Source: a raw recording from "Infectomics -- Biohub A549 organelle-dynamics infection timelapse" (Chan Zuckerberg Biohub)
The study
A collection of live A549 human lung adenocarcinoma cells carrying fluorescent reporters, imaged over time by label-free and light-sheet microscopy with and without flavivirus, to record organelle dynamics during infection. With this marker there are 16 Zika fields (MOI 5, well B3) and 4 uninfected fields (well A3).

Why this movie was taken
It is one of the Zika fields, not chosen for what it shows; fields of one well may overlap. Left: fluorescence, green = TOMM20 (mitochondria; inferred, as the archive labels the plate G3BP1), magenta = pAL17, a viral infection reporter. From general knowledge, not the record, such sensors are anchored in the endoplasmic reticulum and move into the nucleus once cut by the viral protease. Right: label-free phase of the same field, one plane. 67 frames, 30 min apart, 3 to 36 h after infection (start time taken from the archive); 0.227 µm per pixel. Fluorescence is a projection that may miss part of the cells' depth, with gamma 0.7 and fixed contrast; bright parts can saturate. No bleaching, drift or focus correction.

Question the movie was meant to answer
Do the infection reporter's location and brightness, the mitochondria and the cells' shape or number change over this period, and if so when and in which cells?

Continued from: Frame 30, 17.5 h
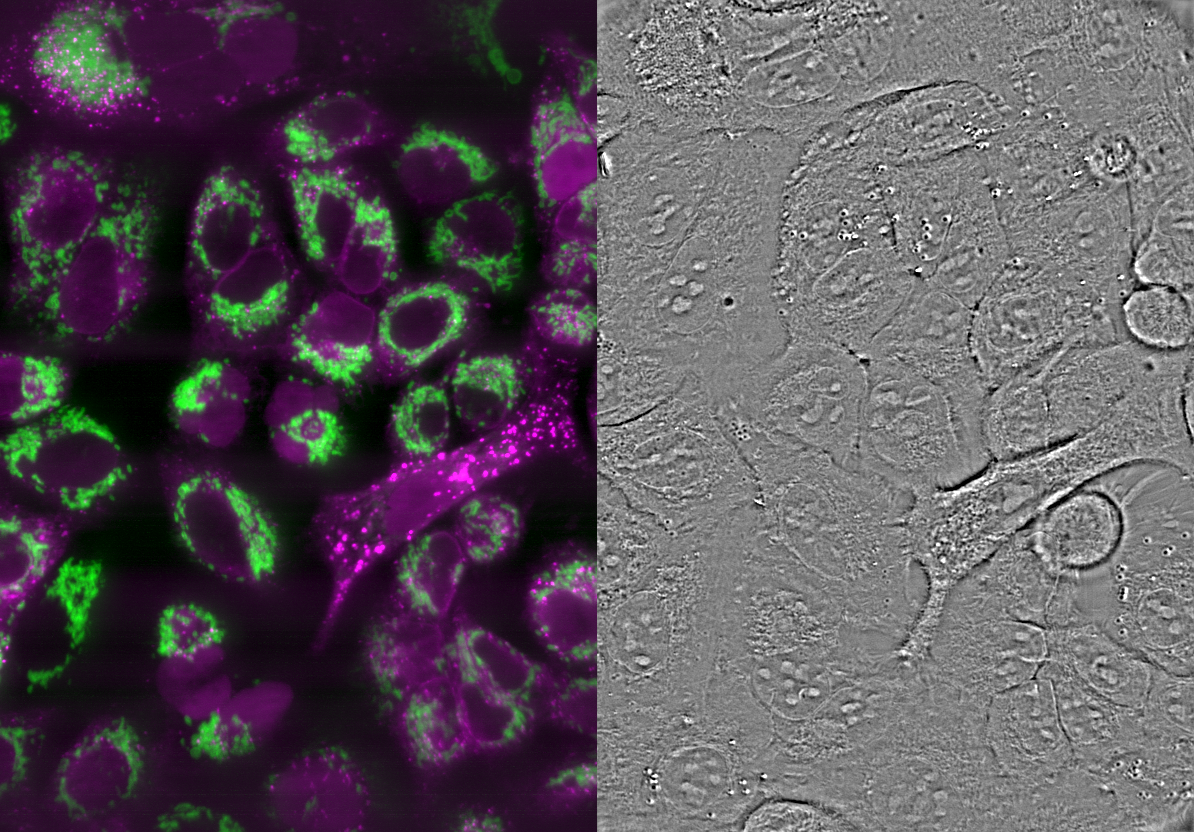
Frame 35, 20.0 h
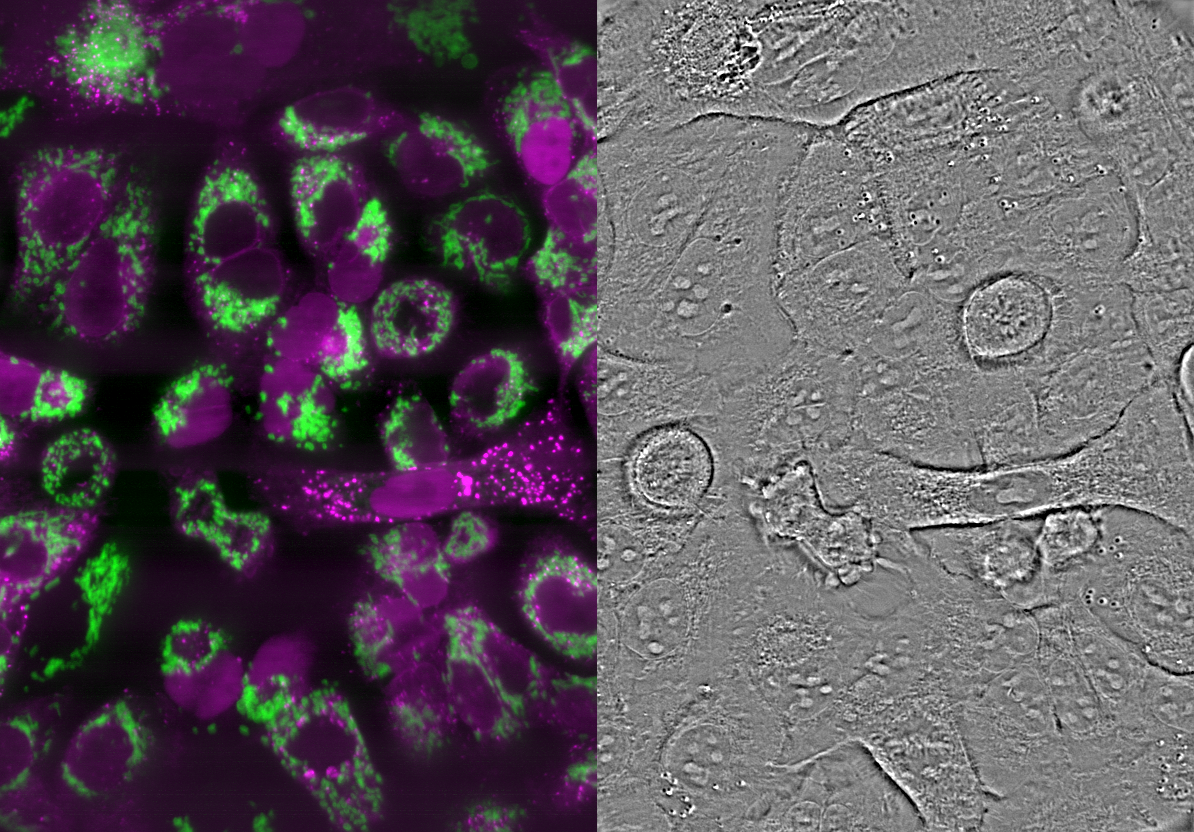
Nuclear reporter strengthens in several cells, making protease cleavage more plausible. The upper-right nucleus leads, at nearly twice its cytoplasm by 20 h. The puncta-rich nucleus overtakes its cytoplasm at about 18.5 h and is a smooth, sharply bounded oval by 19.5 to 20 h; a thicker cell should brighten both compartments, so a shift into the nucleus fits better, though compaction as the cell elongates could contribute. Several central daughter nuclei also fill. In the daughters beside the former teardrop gap, one nucleus begins to dent toward the zone that its mitochondria avoid.

Mitosis still completes elsewhere. The elongated cell left of the puncta-rich cell rounds by 19 to 19.5 h and is cleaving by 20 h, its mitochondria partitioned into both blebbing halves. A left-side cell and one in the upper island are round by 20 h. A lower cell whose nucleus was already filled with reporter retracts and loses its nuclear outline by 19.5 h, as in envelope breakdown. The cell rounded since 16.5 h divides only by 20 h, a slow mitosis beside the roughly one-hour ones, perhaps from delayed chromosome alignment; a viral cause is unproven.

In the granular cell at the top, dark vacuoles appear beside the nucleus by 19.5 h.

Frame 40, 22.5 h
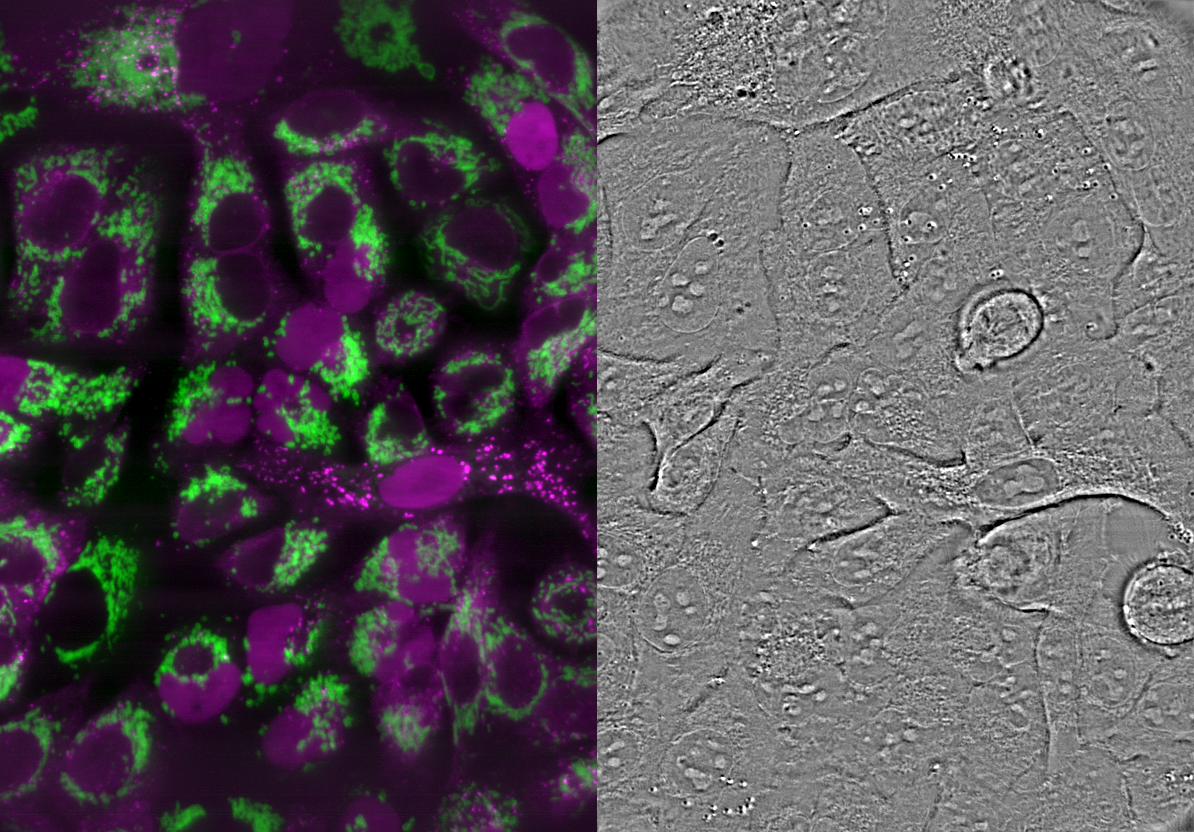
Reporter-filled nuclei are now a group, not isolated cells. Besides the puncta-rich and upper-right nuclei, the central daughters and the lower cells stand above or level with their cytoplasm, while many neighbours stay dark with only a lined envelope. The puncta-rich cell's deposits shrink and its left cytoplasm dims as its nucleus stays bright, which favours redistribution over thickness. Uninfected fields show no comparable filled nuclei, so protease cleavage is the likely cause.

Both sisters beside the former teardrop gap now have nuclei curved around a round, mitochondria-free zone, and the lobed nucleus of one central daughter has opened into a cluster of separate lobes.

Most mitoses finish. The elongated and left round cells are paired daughters by 20.5 h and flatten by 22.5 h. The reporter-filled lower cell also divides by 20.5 h and one daughter's nucleus refills by 21.5 h, so nuclear reporter does not exclude division. Of the slow-mitosis pair, one daughter flattens beside its neighbour while the other stays a granular body apparently lying over that neighbour. The upper-island cell stays round for over 2.5 h; its mitochondria become thread-like and fill the dark centre, and by 22.5 h it bulges on one side, perhaps late mitotic exit or early damage. A large right-edge cell rounds by 22 h.

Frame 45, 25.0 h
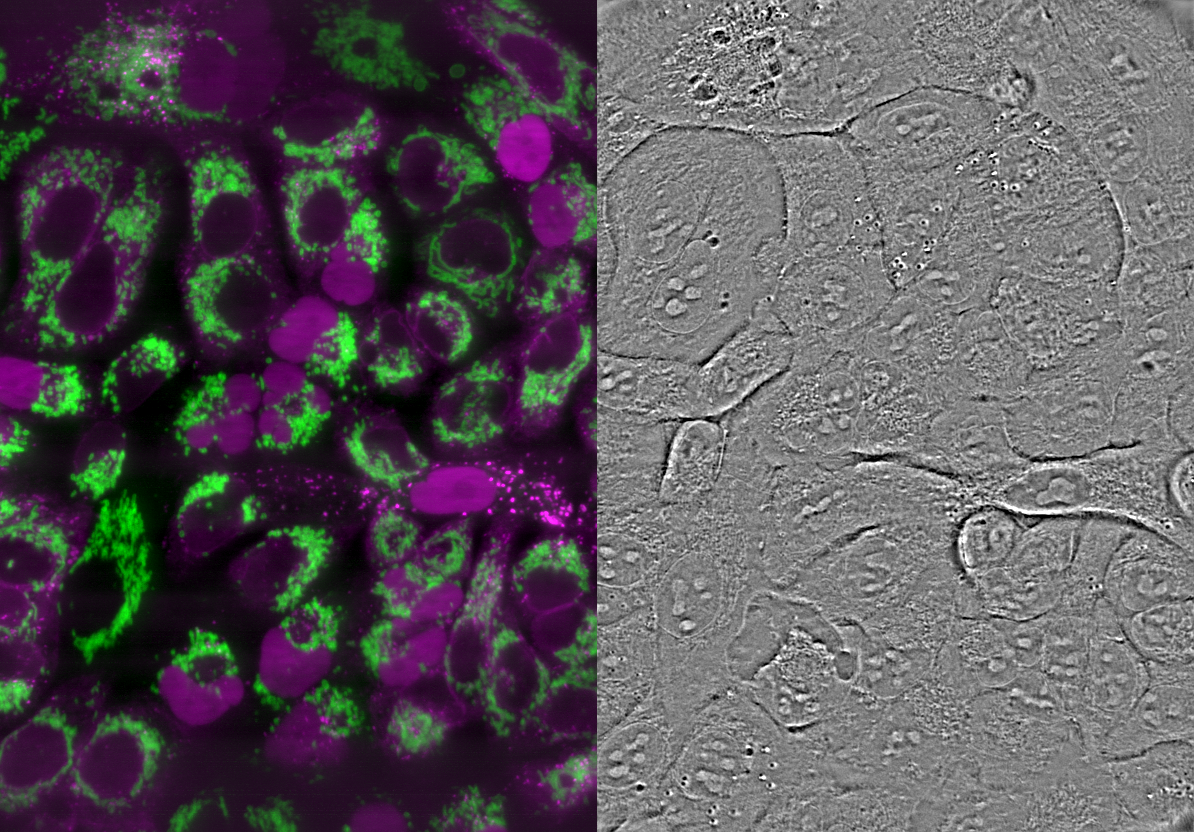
Reporter continues to clear from the cytoplasm and concentrate in a subset of nuclei. The upper central nucleus rises by about a third while its surroundings dim and now stands at about twice their level; the upper-right, puncta-rich and lower nuclei stay bright, and a left-edge and lower-right nuclei join them. Many neighbours remain dark, so any protease activity is uneven.

Stress signs are local. In the granular top cell the vacuoles, present since 19.5 h, swell, and a round hole free of mitochondria persists beside its nucleus. Vesicle-filled cells also occur in uninfected fields, so this cannot be assigned to Zika. One of the two sisters beside the former teardrop gap retracts from 24 h and turns granular, with a smooth area, a thinned margin or a gap, opening beside it; its kidney-shaped, reporter-filled nucleus stays intact, so this is not mitotic rounding. Early cytopathic damage is possible.

The upper-island cell divides by 23 h, so its thread-like mitochondria and bulge preceded a late division, not failed cytokinesis. The right-edge cell also divides by 23 h, and both pairs flatten. Below the puncta-rich cell, the slow-mitosis pair's second daughter settles and spreads beside its sister by 25 h, each with its own mitochondrial ring, which supports the division at 20 h.

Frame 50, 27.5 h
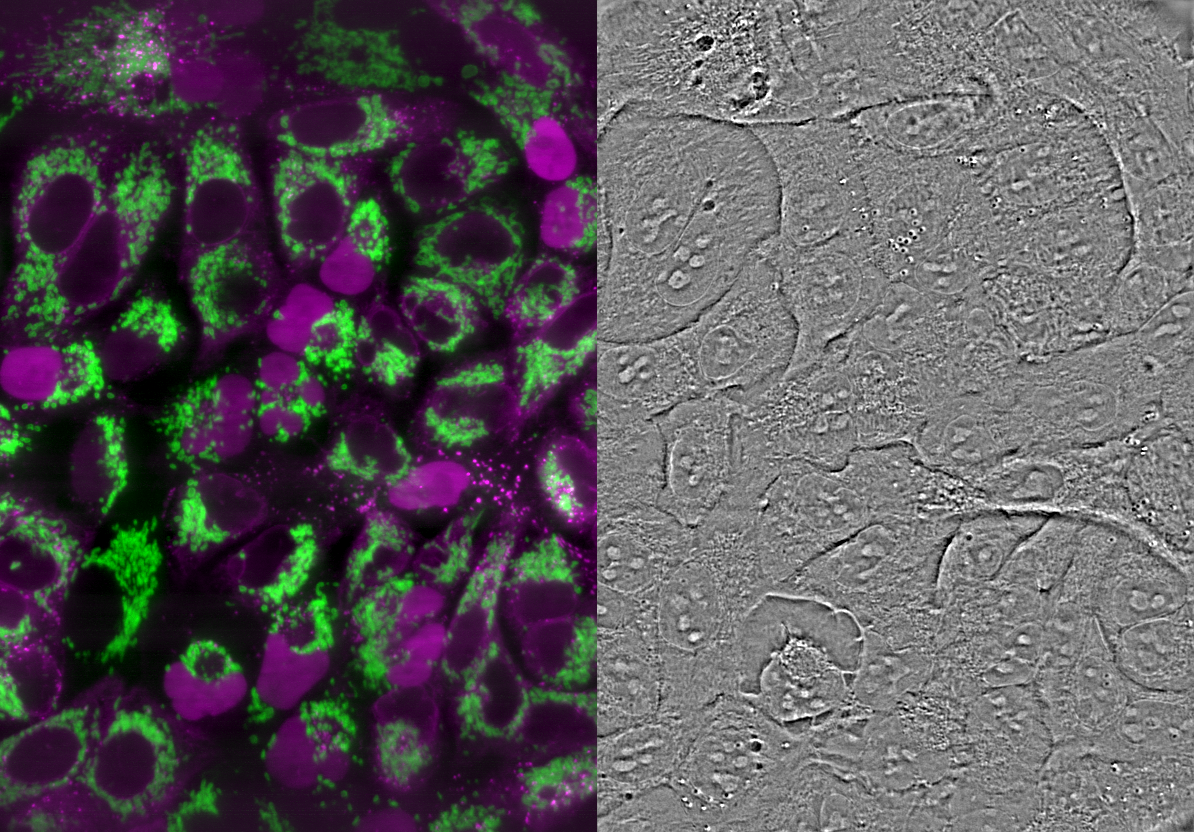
About a dozen nuclei are now filled with reporter, and several of their cells keep a round zone beside the nucleus that excludes mitochondria. In the retracted lower cell and its sister such a zone has been present since shortly after their birth at 13 h; the mitochondrial cap now closes into a ring and the nucleus stays kidney-shaped around it. Similar holes adjoin the left-edge and upper-central nuclei. Flaviviruses gather ER into perinuclear replication compartments (PMC10754076), so this fits infection, but the zones began like a post-mitotic centrosome and Golgi region and may still be that, enlarged.

Nuclear reporter remains patchy: filled nuclei lie beside dark ones with only a lined envelope. The puncta-rich cell's nucleus broadens, yet stays more than twice as bright as its cytoplasm.

The top cell's vacuoles become fewer and its mitochondria extend into radiating threads, but a mitochondria-free hole remains, so recovery is uncertain. The lower cell keeps a smooth area beside it without detaching.

The pair below the puncta-rich cell flattens into two cells with separate nucleoli. No new mitotic rounding is clear, perhaps because crowding or infection slows cycling, or by chance.

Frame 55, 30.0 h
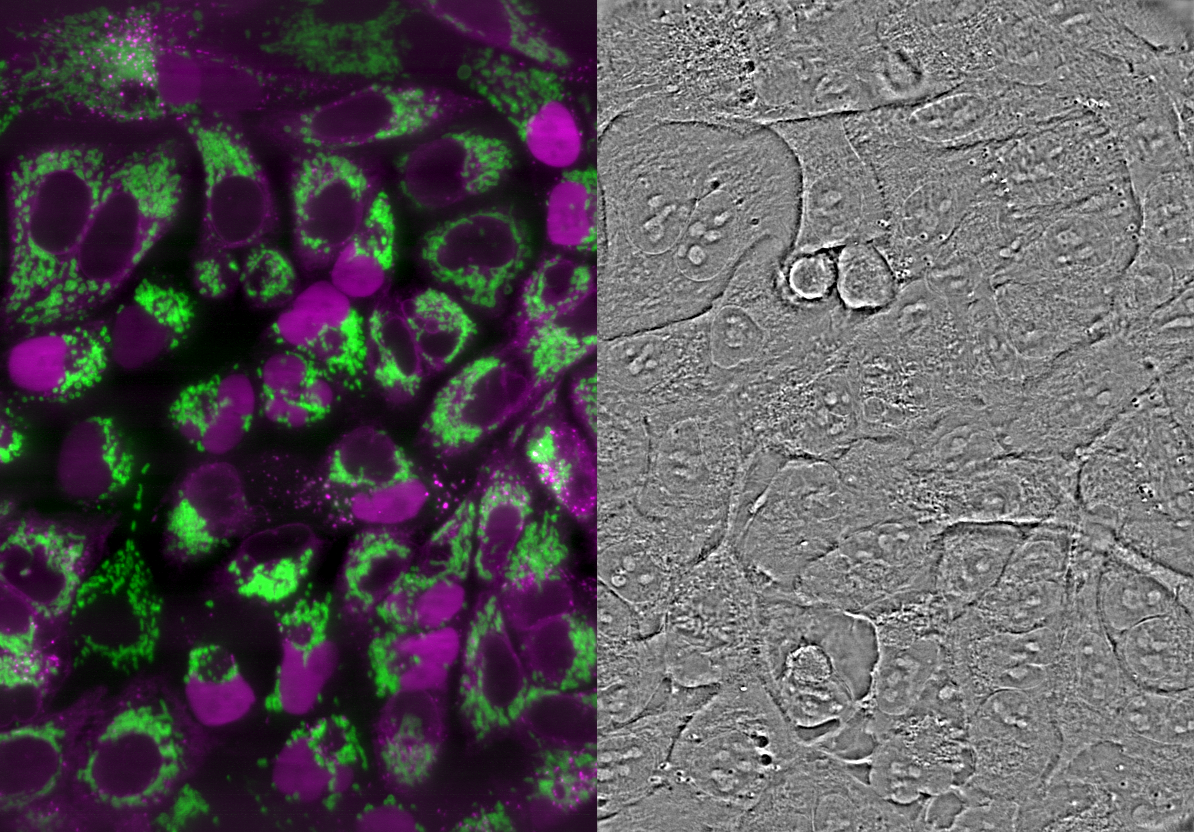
Zika-compatible reporter redistribution is probably recruiting more cells, though still patchily. Two nuclei on the left side of the field, sisters from the division at 20.5 h, gain smooth reporter signal gradually, rising by about 40 to 50% between 27.5 and 30 h. They remain far dimmer than the left-edge nucleus beside them. Neither cell rounds and the rise comes many hours after their birth, so post-mitotic recovery does not explain it; persistence would strengthen protease cleavage. The puncta-rich cell's nucleus stays bright as it shifts left, while its deposits on the far side thin out.

Another cell, in the upper island beside the large binucleate-looking one, rounds by 28.5 h and divides by 29.5 h. Its nucleus was dark beforehand, so the earlier lull was not a general arrest.

The mitochondria-free zone in the lower cell narrows but persists, its nucleus still concave toward it, so it is a lasting structure of variable size; that fits either a replication compartment or a centrosome and Golgi region. The cell stays attached. To its left, a reporter-poor cell's dense mitochondrial column loosens into sparse grains around its dark nucleus, probably as it spreads, though fragmentation is possible. The top cell's vacuoles are smaller in phase.

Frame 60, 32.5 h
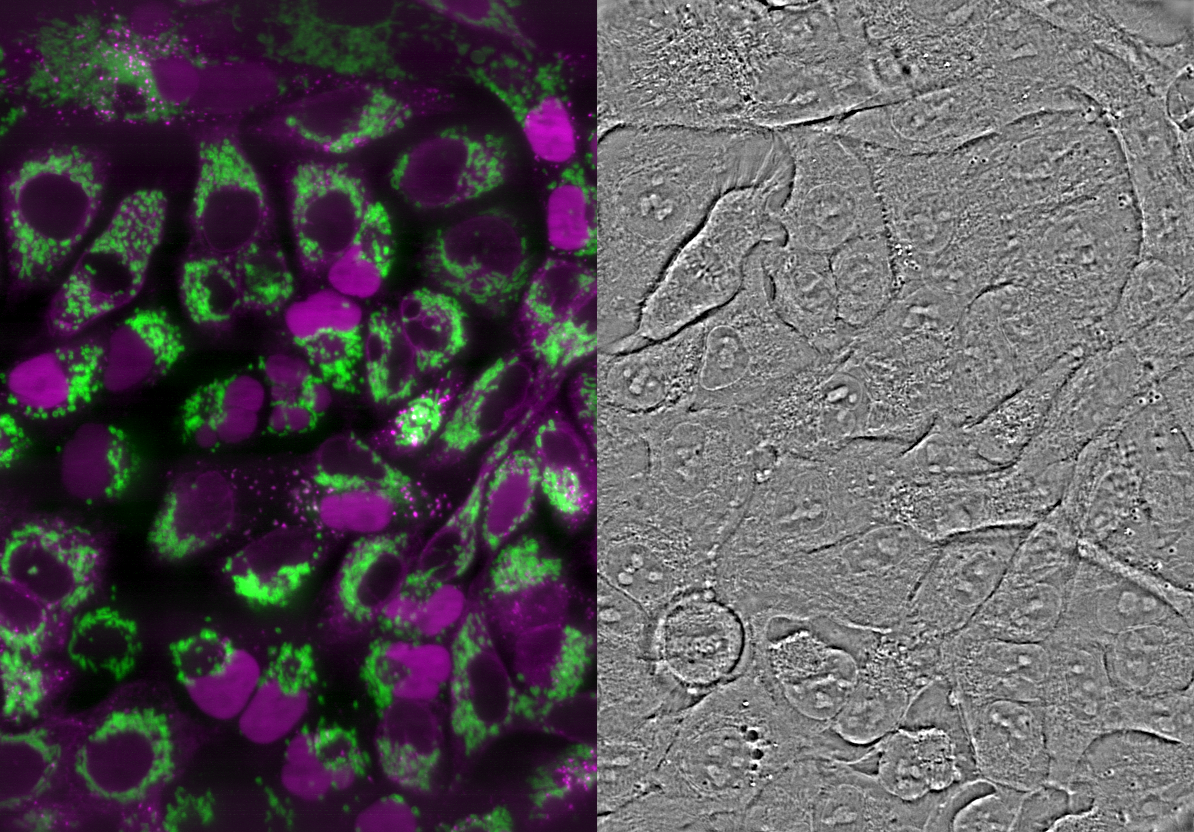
Retraction now involves a second cell with a reporter-filled nucleus, which could be early cytopathic damage. This lower cell, born at 20.5 h, is contracted by 31 h, granular with gaps around its edge, yet stays attached; the first retracted cell is still drawn in. Mitochondria-free zones persist in both and in the cell between them, where grains ring a clear area against the nucleus. This keeps viral replication sites possible, beside an enlarged centrosome and Golgi region. The two newly brightened left nuclei hold or increase their signal, which supports cleavage.

The reporter-poor cell's loosened mitochondria were heralding mitosis, not spreading: it is round by 30.5 h. A dark bar, probably aligned chromosomes, persists at 32.5 h, suggesting delayed anaphase. The large binucleate-looking cell is actually two cells: a boundary appears by 31.5 h, and the right one then retracts as mitochondria invade its nuclear area, probably entering mitosis.

The upper-island daughters flatten. Near the centre, a compact, puncta-bearing cell appears by 31 h and spreads into a spindle, probably a floating cell re-attaching.

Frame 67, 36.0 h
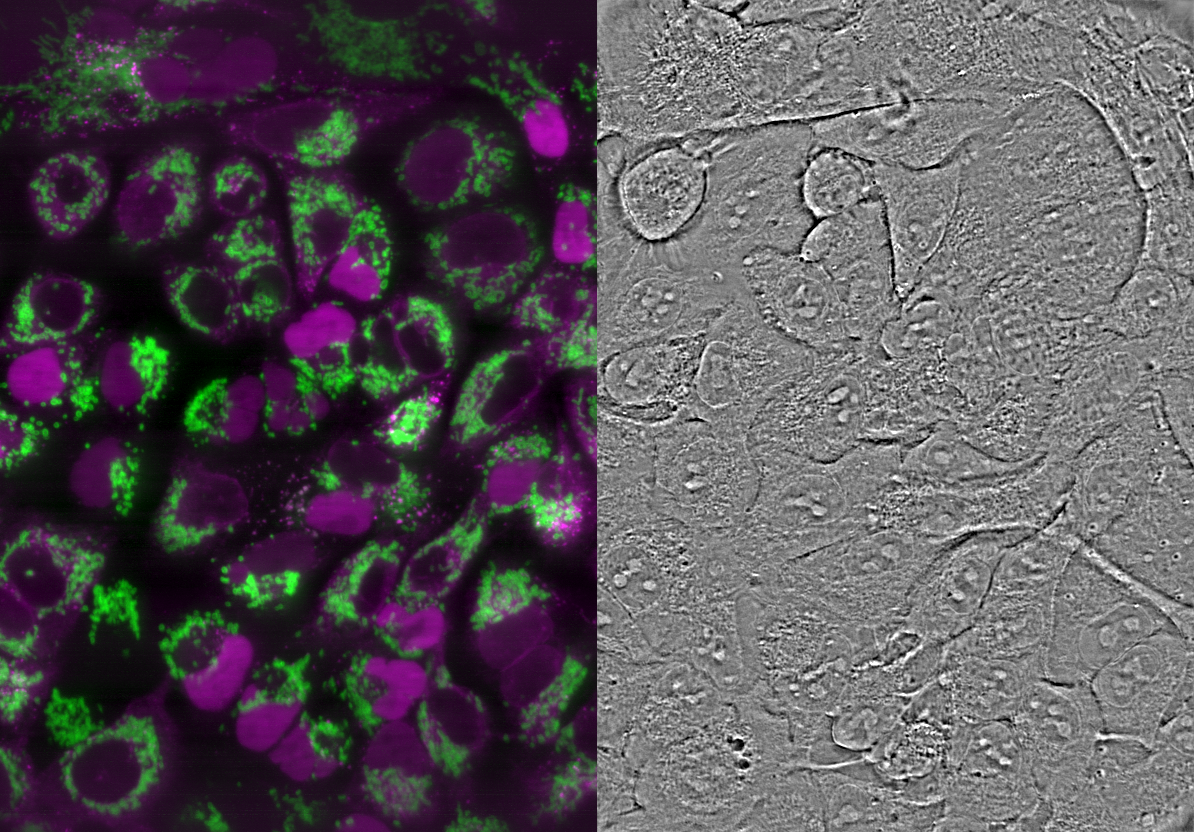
Division continues to the end, but in cells whose nuclei lack strong reporter signal. The round cell with the dark bar divides by 33 h, so its anaphase was late but succeeded. The elongated upper-island cell divides by 33.5 h without ever becoming fully round, and smooth nuclear haze returns to its daughters. A neighbour goes from interphase at 34 h to two compact daughters by 35 h, and another rounds by 36 h, its mitochondria dispersed into grains.

The reporter-filled nuclei, including the two left ones, stay bright, and none of these cells divides here; the upper-right cell has little reporter left outside its nucleus. Their mitochondria remain packed to one side, often as coarse grains. Infection slowing their cycle is possible, but few cells are sampled.

The first retracted lower cell spreads again and the space around it closes by 33.5 h, so its retraction was reversible; the second stays compact and granular but attached. In another A549 protease-reporter line, over half of cells died within 16 h of nuclear translocation (PMC5850402); here cells with filled nuclei remain attached at least that long. Two uninfected fields show no comparable filled nuclei, so by 36 h patchy protease activity is the likely reading, without visible cell loss.

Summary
A549 cells crawl, divide and fill gaps while Zika, if established, translates at the ER. There its protease should cut pAL17 and send the reporter into the nucleus, as a similar Zika reporter does in A549 cells (PMC5850402). At 3 to 10.5 h the reporter marks ER, nuclear envelopes and puncta, with a dim nuclear haze lost at mitosis and restored as envelopes reform. Divisions recur from 3.5 h, and the teardrop gap closes by about 17 h.

The first interphase nucleus to fill is the upper-right one, from about 13 h: it passes its cytoplasm at about 15.5 h, is nearly twice as bright by 20 h, and has little cytoplasmic signal left by 36 h. The puncta-rich nucleus follows from about 16.5 h and exceeds its cytoplasm at about 18.5 h. Central and lower nuclei join between 18 and 25 h, and about a dozen are filled by 27.5 h beside many dark ones. Vacuolation (from 19.5 h) and retraction (from 24 h) partly reverse, and no clear death appears. Dark-nucleus cells still divide up to 35 h.

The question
The reporter clearly changes, from ER and puncta to a smooth nuclear fill, in a subset of cells. Dark neighbours argue against a field-wide imaging change. A second field of the infected well shows the same shift, and two uninfected fields followed for the same period show no comparable filled nuclei, so protease cleavage is the likely cause. Infection of each cell was not tested directly.

Mitochondria become coarse, one-sided or ring-like around a clear zone in many filled-nucleus cells, yet the lower sisters' rings date from 14 h, just after division, so this is suggestive only. Cell number rises through division. Shape changes are mostly mitotic or reversible, and uninfected cells also carry abundant vesicles, so the vacuoles cannot be assigned to virus.

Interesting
Mitochondria-free zones persist beside filled nuclei, which become kidney-shaped around them from about 20 h, clearest in the lower sisters. They could be the ER-rich replication compartments known in flavivirus infection (PMC10754076) or an enlarged centrosome and Golgi region. The zones are certain, their identity is not. Staining for double-stranded RNA, NS3, pericentrin and a Golgi marker would separate these.

Division and nuclear reporter separate late but not absolutely: cells dividing after 28 h had dark nuclei, yet a lower cell with a filled nucleus divided at 20.5 h and a daughter refilled within an hour. Infection may slow the cycle. The lower central pair, born at 10 h, rebuilt lobed nuclei, and one mitosis lasted about 3.5 h; Zika can disturb spindles in some other lines (PMC5303270), but lobed nuclei occur uninfected too. Lineage tracking with chromosome and cell-cycle markers, in both wells, would test a link.

The puncta-rich cell loses most of its deposits between 17.5 and 36 h while its nucleus stays bright. Cleavage may release stored reporter, or lysosomes may degrade it, but reporter also fades in uninfected fields, so bleaching or dilution probably contributes. A lysosome dye, a protease inhibitor and a cleavage-resistant reporter would test it.

